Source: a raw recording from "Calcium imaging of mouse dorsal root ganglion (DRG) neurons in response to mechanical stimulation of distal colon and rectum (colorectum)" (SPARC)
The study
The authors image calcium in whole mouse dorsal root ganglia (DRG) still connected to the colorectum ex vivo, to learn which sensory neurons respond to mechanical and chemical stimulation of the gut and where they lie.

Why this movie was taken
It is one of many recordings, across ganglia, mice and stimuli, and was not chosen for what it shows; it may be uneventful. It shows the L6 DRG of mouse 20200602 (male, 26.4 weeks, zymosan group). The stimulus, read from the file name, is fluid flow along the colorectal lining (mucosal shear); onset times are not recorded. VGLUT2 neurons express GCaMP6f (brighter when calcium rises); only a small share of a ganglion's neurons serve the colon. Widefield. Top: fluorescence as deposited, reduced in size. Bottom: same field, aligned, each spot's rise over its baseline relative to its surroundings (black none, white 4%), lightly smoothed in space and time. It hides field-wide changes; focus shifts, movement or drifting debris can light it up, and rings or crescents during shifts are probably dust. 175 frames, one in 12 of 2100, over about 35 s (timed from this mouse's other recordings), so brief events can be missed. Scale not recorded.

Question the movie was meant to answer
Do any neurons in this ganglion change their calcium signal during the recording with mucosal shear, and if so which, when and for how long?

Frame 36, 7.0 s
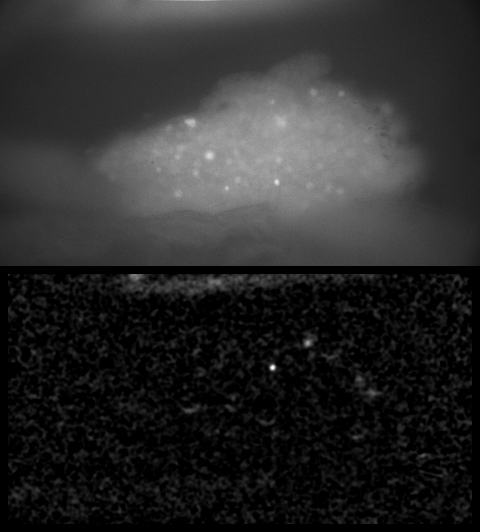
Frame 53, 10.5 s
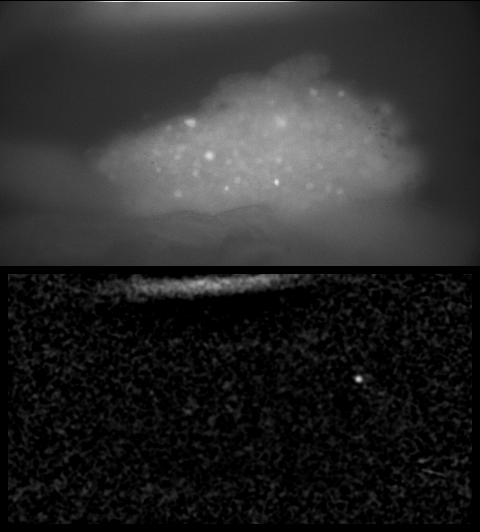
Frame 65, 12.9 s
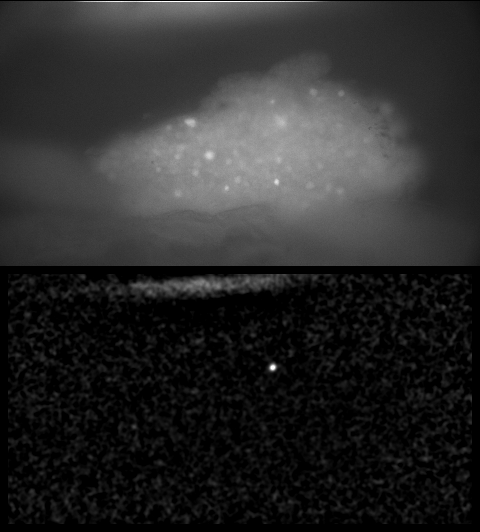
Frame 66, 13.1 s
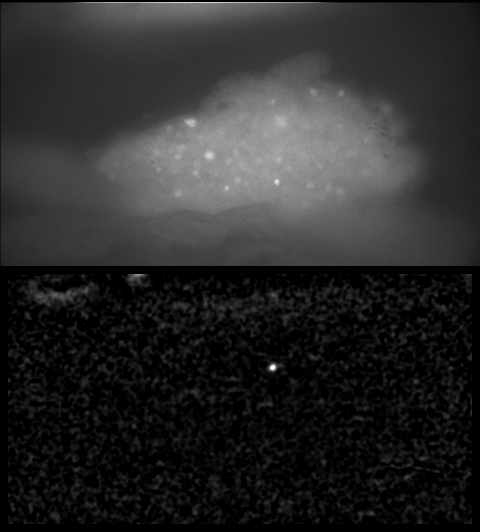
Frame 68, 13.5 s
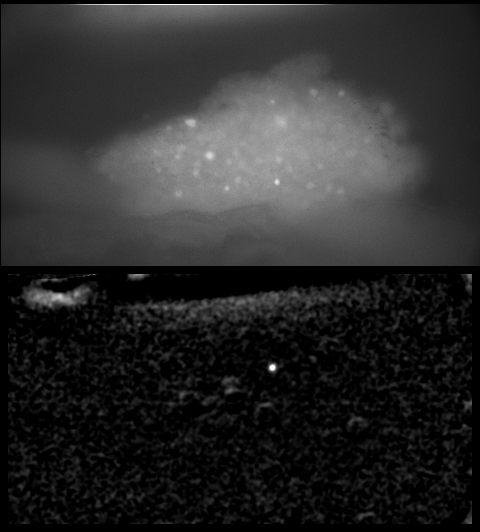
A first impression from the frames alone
One VGLUT2 neuron alternates between long calcium plateaus and rests, out of step with the presumed stimulus. Seen: the soma does not stand out at rest. It rises from about 4.8 s, over a second before the main jolting, falls near baseline by 10.5 s, is elevated again from about 11.4 to 29 s, rests, and rises a third time from about 33.4 s after the tissue has steadied. It stays compact and fixed while bright neighbours hold steady. Established: GCaMP6f decays too fast to hold plateaus this long without continued calcium entry. Inference: the cell has two states, sustained firing and silence, with very unequal durations (about 5 s, then about 17 s). This could be ectopic or ongoing firing in a zymosan-group ganglion, a slow intrinsic bursting mechanism, or drive from a peripheral target other than the stimulated mucosa.

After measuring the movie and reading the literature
One sensory neuron spot stays bright for seconds
In a mouse sensory ganglion attached to the colon, one small fixed spot brightened in two long stretches of about 5 and 16 seconds and had begun a third when the recording ended; this calcium signal is real, but its cause, and whether it is independent of the flow stimulus, remain untested.

One spot in one movie shows two complete long calcium plateaus and the start of a third. Two limits come first. Its independence from the flow stimulus is not demonstrated: it is on for 79% of the inferred flow window and 31% of the remaining time, with P=0.16 by circular shift. And it did not recur in either of the two same-plane recordings opened.

What is seen is solid. In the deposited fluorescence the spot rises at 4.8 s, falls by 10.0, is up from 11.3 to 26.9 s and rises again at 33.2 s, with little change across thresholds. The three events share a position to a quarter pixel. Aligned and unaligned traces agree at r=0.998, bright neighbours stay flat and movement does not predict it. Keeping one frame in 12 cannot create second-long plateaus, though it may hide or alias fast spikes; the trace used no temporal averaging or relative-display panel.

What it means is less certain. Sustained firing is my preferred reading, at about 45%. In this preparation spike transients last about 1.3 s and sum above 0.5 Hz, so long elevations need continuing calcium supply. Yet the plateaus carry no more ripple than the rests, and a simulation shows that ordinary firing at 1-6 Hz should leave visible ripple with the decay measured in a neighbouring cell; regular firing near 10 Hz or faster would be needed. The paper gives about 5 Hz as the ceiling for mouse colorectal afferents. Slow calcium without matching spikes, perhaps in a stressed cell or a process, is therefore a serious rival. The source is narrow and 1.4 px off a dim resting soma, so even 'soma' is an inference.

For timing, neuron B, which answers four times in the distension movie, serves as a stand-in for the missing log. It is active from 6.8 to 31.2 s, and movement starts at 6.3-6.6 s. Two of the spot's three onsets lie outside that window, one inside. A small field dimming at 4.0-4.4 s just precedes the first, so an early disturbance is possible. The Lyr1_4s event comes from another source.

Two plateaus do not establish a two-state cell. Long elevations occur in other cells, including an L1 movie labelled saline, so a zymosan link is untested. The nearest paper I opened, PMC11017743, reports spontaneous DRG calcium activity in inflamed and control mice. What remains new is one example with unknown cause. The full-rate trace, valve log and nerve block would decide it.

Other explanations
(1) Slow calcium without matching spikes (store release, slow channel entry, or a stressed or damaged cell or process), about 30%. FOR: no ripple, near-linear 7 s fall, source narrower than events C and D (3.8 against 5.0-5.1 px) and off-centre from the resting soma. AGAINST: first onset takes only about 1 s; two later falls and rises show reversibility. (2) Unreliable or variable response to shear or to opening of the flow system, about 20%. FOR: 79% against 31% occupancy, the field dimming before onset. AGAINST: first onset about 2 s before cell B (6.8 s), third onset after B has ended (31.2 s), silence in Lyr1_4s, occupancy P=0.16. (3) Focus, motion, dust, debris, display processing, under 5%: checks. (4) Zymosan-linked ectopic firing: untested. The L1 movie labelled saline has long elevations in 3 of 4 listed sources, two of them decaying from the movie start, and its file name carries the zymosan mouse's date, so the label itself is uncertain. (5) Drive from another target such as muscle or cut nerve ends: included in the main reading, not separable.

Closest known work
Nearest: PMC11017743 (opened): in vivo GCaMP6s, mouse L4 DRG, 31.5% of neurons spontaneously active after CFA and 10.2% in controls, 91.9% of transients blocked by lidocaine on the nerve. Same: calcium activity without a known stimulus, in inflamed and control animals. Differs: somatic inflammation, in vivo, GCaMP6s, no plateau or pause durations in the passages read. What is left as new: only one example of smooth 5 and 16 s plateaus in an L6 ganglion attached to the colorectum, cause unknown. PMC6513768 (opened) and PMC7991386 (opened): same preparation and indicator calibration; evoked activity. PMC5468463 (not opened, abstract opening seen): ectopic nociceptor firing when Kv7/M control fails.

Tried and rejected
Motion, focus, saturation, duplicate frames, alignment and display scaling as cause: rejected. Lyr1_4s end event as a repeat: rejected, centre (273.3,102.7) against (272.2,101.2), FWHM 5.8 against 3.8 px, static landmarks agreeing within 0.1 px and cells C and D within 0.4 px. Stimulus independence by circular shift: not demonstrated. Ordinary low-rate spike summation: simulated, came out against. Uniqueness: rejected. Sources above 2% for at least 4 s: 1 of 8 listed in the main movie (this one), 2 of 9 in Lyr1_4s, 0 of 6 in Lyr0_3s, 0 of 6 in Lyr2_3s, 3 of 4 in L1 'saline'; Lyr1_3d has 6 of 9 listed, but some, such as the static bright (209,155), are drift. The Lyr1_4s and Lyr1_3d lists are the longest-lasting of 12 and 35 peaks, so these are not rates.

